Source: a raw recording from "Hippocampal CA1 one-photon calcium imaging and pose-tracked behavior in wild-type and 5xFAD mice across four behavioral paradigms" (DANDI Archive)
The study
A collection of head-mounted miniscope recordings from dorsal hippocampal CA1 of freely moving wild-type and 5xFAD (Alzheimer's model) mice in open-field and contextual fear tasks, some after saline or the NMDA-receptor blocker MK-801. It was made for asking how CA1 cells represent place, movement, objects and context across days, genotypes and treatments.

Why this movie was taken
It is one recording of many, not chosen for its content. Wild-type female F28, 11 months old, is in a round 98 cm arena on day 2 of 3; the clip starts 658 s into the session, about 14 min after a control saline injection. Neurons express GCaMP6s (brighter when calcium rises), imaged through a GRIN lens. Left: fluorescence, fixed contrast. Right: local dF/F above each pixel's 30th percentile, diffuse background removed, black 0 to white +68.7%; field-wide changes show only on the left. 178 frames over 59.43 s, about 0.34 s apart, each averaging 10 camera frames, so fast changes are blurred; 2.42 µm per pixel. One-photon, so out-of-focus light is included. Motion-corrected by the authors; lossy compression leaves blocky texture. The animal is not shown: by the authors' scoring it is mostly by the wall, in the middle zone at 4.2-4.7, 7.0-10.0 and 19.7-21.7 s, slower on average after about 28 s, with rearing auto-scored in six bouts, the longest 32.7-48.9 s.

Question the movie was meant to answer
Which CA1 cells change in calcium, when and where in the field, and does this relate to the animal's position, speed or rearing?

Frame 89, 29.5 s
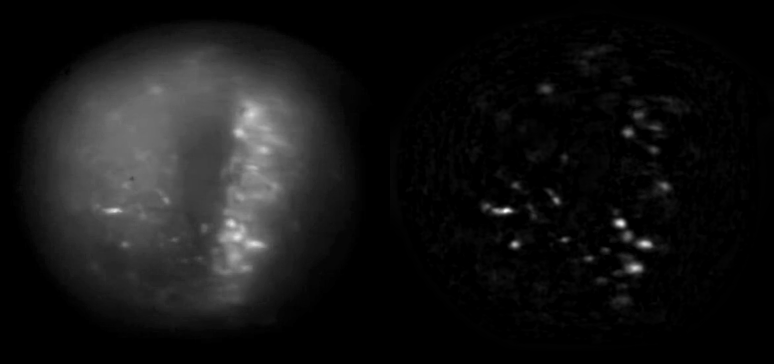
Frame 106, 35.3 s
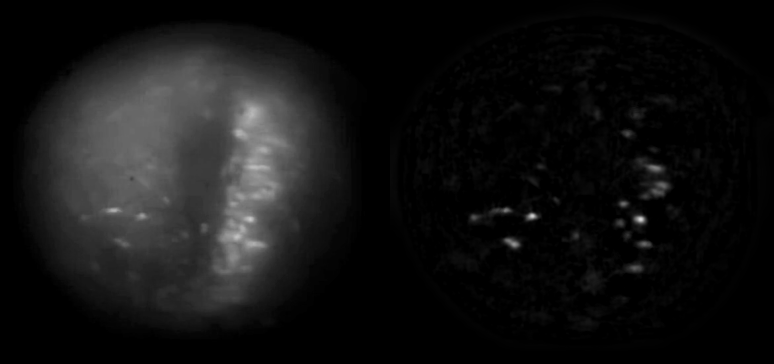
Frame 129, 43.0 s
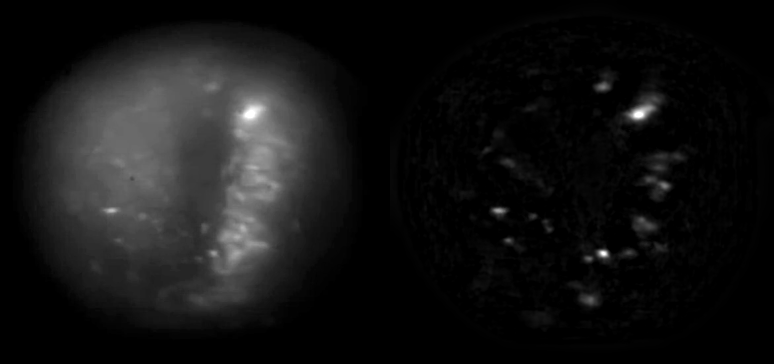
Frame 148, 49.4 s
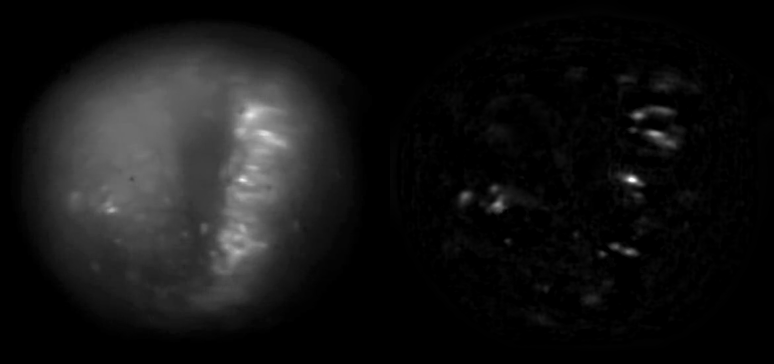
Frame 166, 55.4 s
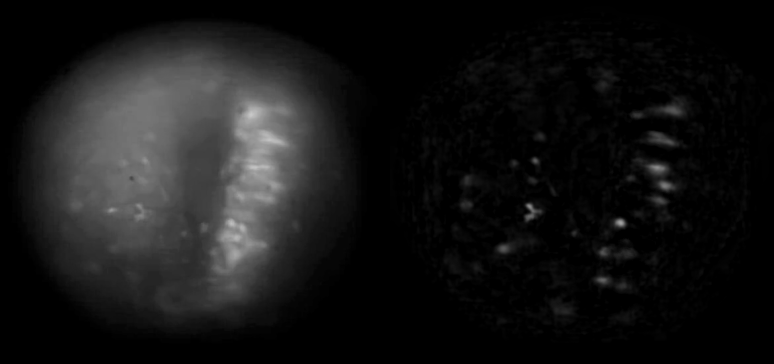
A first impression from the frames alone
An outer mid-strip patch is active mainly while the mouse is slow, a candidate rest-active group. Seen: this patch appears near 28.5 s, about when the slower period starts. It broadens by 30.6 s, remains visible through most of the long auto-scored rearing bout to about 45.7 s, is weak at 47.3-52.4 s, and one of the three sources at 55.4-57.8 s returns to about the same place. The place was quiet before 28 s in the sheets. Notes 14 and 15 conclude that no stable group spans the bout, yet this patch covers much of it. Its timing is nearly opposite to that of the persistent low-strip source. Established: other work describes hippocampal cells active in immobility. Inference: these could be immobility-active cells, cells coding the place where the mouse paused, or overlapping cells replacing each other within the patch. It fades before the bout ends, so the match is imperfect.

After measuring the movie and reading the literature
Patch of overlapping sources, not a shown rest group
A patch of hippocampus that seemed to light up only when the mouse slowed down holds at least four overlapping sources with partly different timing, was just as bright earlier while the mouse moved, and has one source that flashed mainly in slow periods, which one minute of film cannot tell from chance or from coding one spot.

The tests this idea needs, event rates over the whole session and pauses at different wall locations, cannot be run on one minute without coordinates. What follows is limited to one patch in one clip.

The first reader saw an outer patch of the CA1 strip come on as the mouse slowed at about 28 s, last through most of a long rearing-scored bout, fade, and return at 55 s. That later course is right, and the strip did not move.

The claim that the place was quiet before is wrong. In the first 12 s, with the mouse moving at 3-9 cm/s, the same box was as bright as or brighter than in the slow period (53.8, 28.7, 34.5 against 28.3, 34.6, 26.8). Over the clip the patch has almost no slow preference (index 0.07).

Taken apart, it holds at least four sources with their own transients. Most pairs are weakly correlated inside the slow period, though A and D share some activity (0.45-0.60 in all 40 footprint sets). The best reading is the reader's third option: overlapping sources partly replacing one another, smeared by slow indicator decay and one-photon blur. That each source is a cell is inferred.

Source A is worth naming. Five of five strong peaks fall at or below 2 cm/s, but four of five onsets, since the first rise begins just before the mouse slows. Its correlation with speed, -0.50, reaches the floor of a shift test that detects planted slow-confined events 78% of the time, and holds in 40 of 40 footprint sets. Against this, A is silent at 16-18 and 52-54 s, was chosen after viewing, and in 58% of shifted speed records some source correlates as strongly. The field has 8 of 103 slow-preferring sources against a chance median of 22. B and C keep a slow preference in 33 and 35 of 40 footprint sets, which goes against my reading, but lose it when merged with sources 3-7 px away. D shows none to speak of.

The other movies do not establish a group. The same mouse on day 1 never rested in its clip. Of two MK-801 mice with rest and running, one shows no excess of slow-preferring sources, and one is above chance on one of two indices.

Nearest in print, CA1 place cells signal location during stops (PMC13400744), and local clustering of place tuning was not found with better resolution (PMC12933062). Nothing new is established here. The archive's full traces and tracking could decide whether A codes rest or place. A one-minute excerpt with a single long slow period could by itself give an apparent preference.

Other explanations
Probabilities for A's timing (sum about 100%): place or wall-location coding 35%, chance timing chosen after looking 40%, immobility preference 20%, rearing 5%.
1) Place. For: the mouse is by the wall and nearly still for most of 28-50 s; place coding in CA1 is established. Against: untested; no coordinates.
2) Immobility cell. For: 5 of 5 strong peaks and 4 of 5 onsets in slow bins; r -0.50, p 0.007, stable in 40 of 40 footprint sets. Against: first rise begins in the 5 cm/s bin (though within about 0.5 s of the change, and bins are 2 s means); silent at 16-18 and 52-54 s; one long slow period dominates.
3) Chance. For: 8 of 103 sources exceed the slow index cut against a shift median of 22; in 58% of shifts some source matches A's r, and in all shifts one beats its index. Against: shifted signals are slow and the null is coarse, so a true single cell could be hidden.
4) Rearing. A's peaks at 33.6, 35.6 and 42.3 s are inside the long bout, 28.9 and 55.7 s outside any bout, and A is silent in the bouts at 5.6-24.1 s.
For the patch: 5) stable anatomical rest-active group, about 5-8%. Correlation between sources falls from 0.38 at 6-10 px (15 pairs) to 0.09 at 10-15 px and 0.03-0.05 beyond, but A-D and the slow preference of demixed B and C speak for it. 6) Motion, focus or bleaching, under 5%: strip stable; field brightness falls from about 80-94 to 69-72 as the patch rises. A left-hand region of the field does show apparent shifts up to 2.5 px, possibly from changing active cells, but not the strip.

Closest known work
Nearest: PMC13400744 (passages opened): CA1 place cells in head-fixed mice keep encoding location in immobility, about half raising in-field firing in active immobility; it cites an immobility code in CA2. Same: CA1 activity during stops. Differs: electrophysiology, position known, no local patch. What is left as new here: nothing established; only an untested local cluster.
PMC12933062 (passages opened): two-photon imaging in freely moving mice finds no local clustering of place tuning and excludes pairs under 15 um because of overlap; it reviews earlier claims of small clusters. Differs: place, not rest.
PMC9723144 (passages opened): CA1 calcium event rates in running and quiet wakefulness, control and APP/PS1 mice. Differs: population rates.
PMC9744181 (passages opened): miniscope CA1 cells, centre location and mobility in an open field; no rest patch in the passages read.
PMC8775446 (passages opened): miniscope CA1 place-cell tuning; no rest patch in the passages read.
PMC11888600 (not opened; abstract only): a task for immobility-related events.

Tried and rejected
Image shift at 28 s: rejected; a first attempt failed on a software argument.
NMF on the patch merged neighbours, so footprint regression was used, then jittered 40 times.
An earlier statement that all five of A's strong transients start in slow bins was checked and corrected to 4 of 5 onsets, 5 of 5 peaks.
Positive control for the shift test: a perfect slow-locked trace gives r -0.76, p 0.007; five random events confined to slow bins reach p<0.05 in 78% of 300 trials. It cannot separate slowness from place.
Excess of slow-preferring sources, slow index: main 8 of 103 (null median 22, 95% 39); F34 10 of 123 (26, 64); F08 11 of 110 (4, 16). By r<-0.35: main 8 (11, 26); F34 7 (11, 44); F08 25 (10, 17), above chance.
F28 day 1, aligned by 0.5 degree and 0.3 px, r 0.88: locations B and C peak in the 5 cm/s bin at 43-44 s, A in the 3 cm/s bin at 57 s, the slowest speed in that clip, which does not speak against A. Neighbours such as one near (272,198) leave identity uncertain.
Opposition to the low-strip source: loose (r -0.47 for A); that source decays smoothly from about 28 to 42 s.
Processing: the right panel's 30th-percentile baseline and background subtraction could exaggerate contrast, but the patch rise is also seen in the left panel with a local ring removed. Averaging 10 frames hides fast events, compression blurs edges, and a one-minute excerpt with one long slow period could by itself produce an apparent slow preference.
Not run: whole-session rest-minus-run rates and pauses at different wall locations; the data are not in these clips.

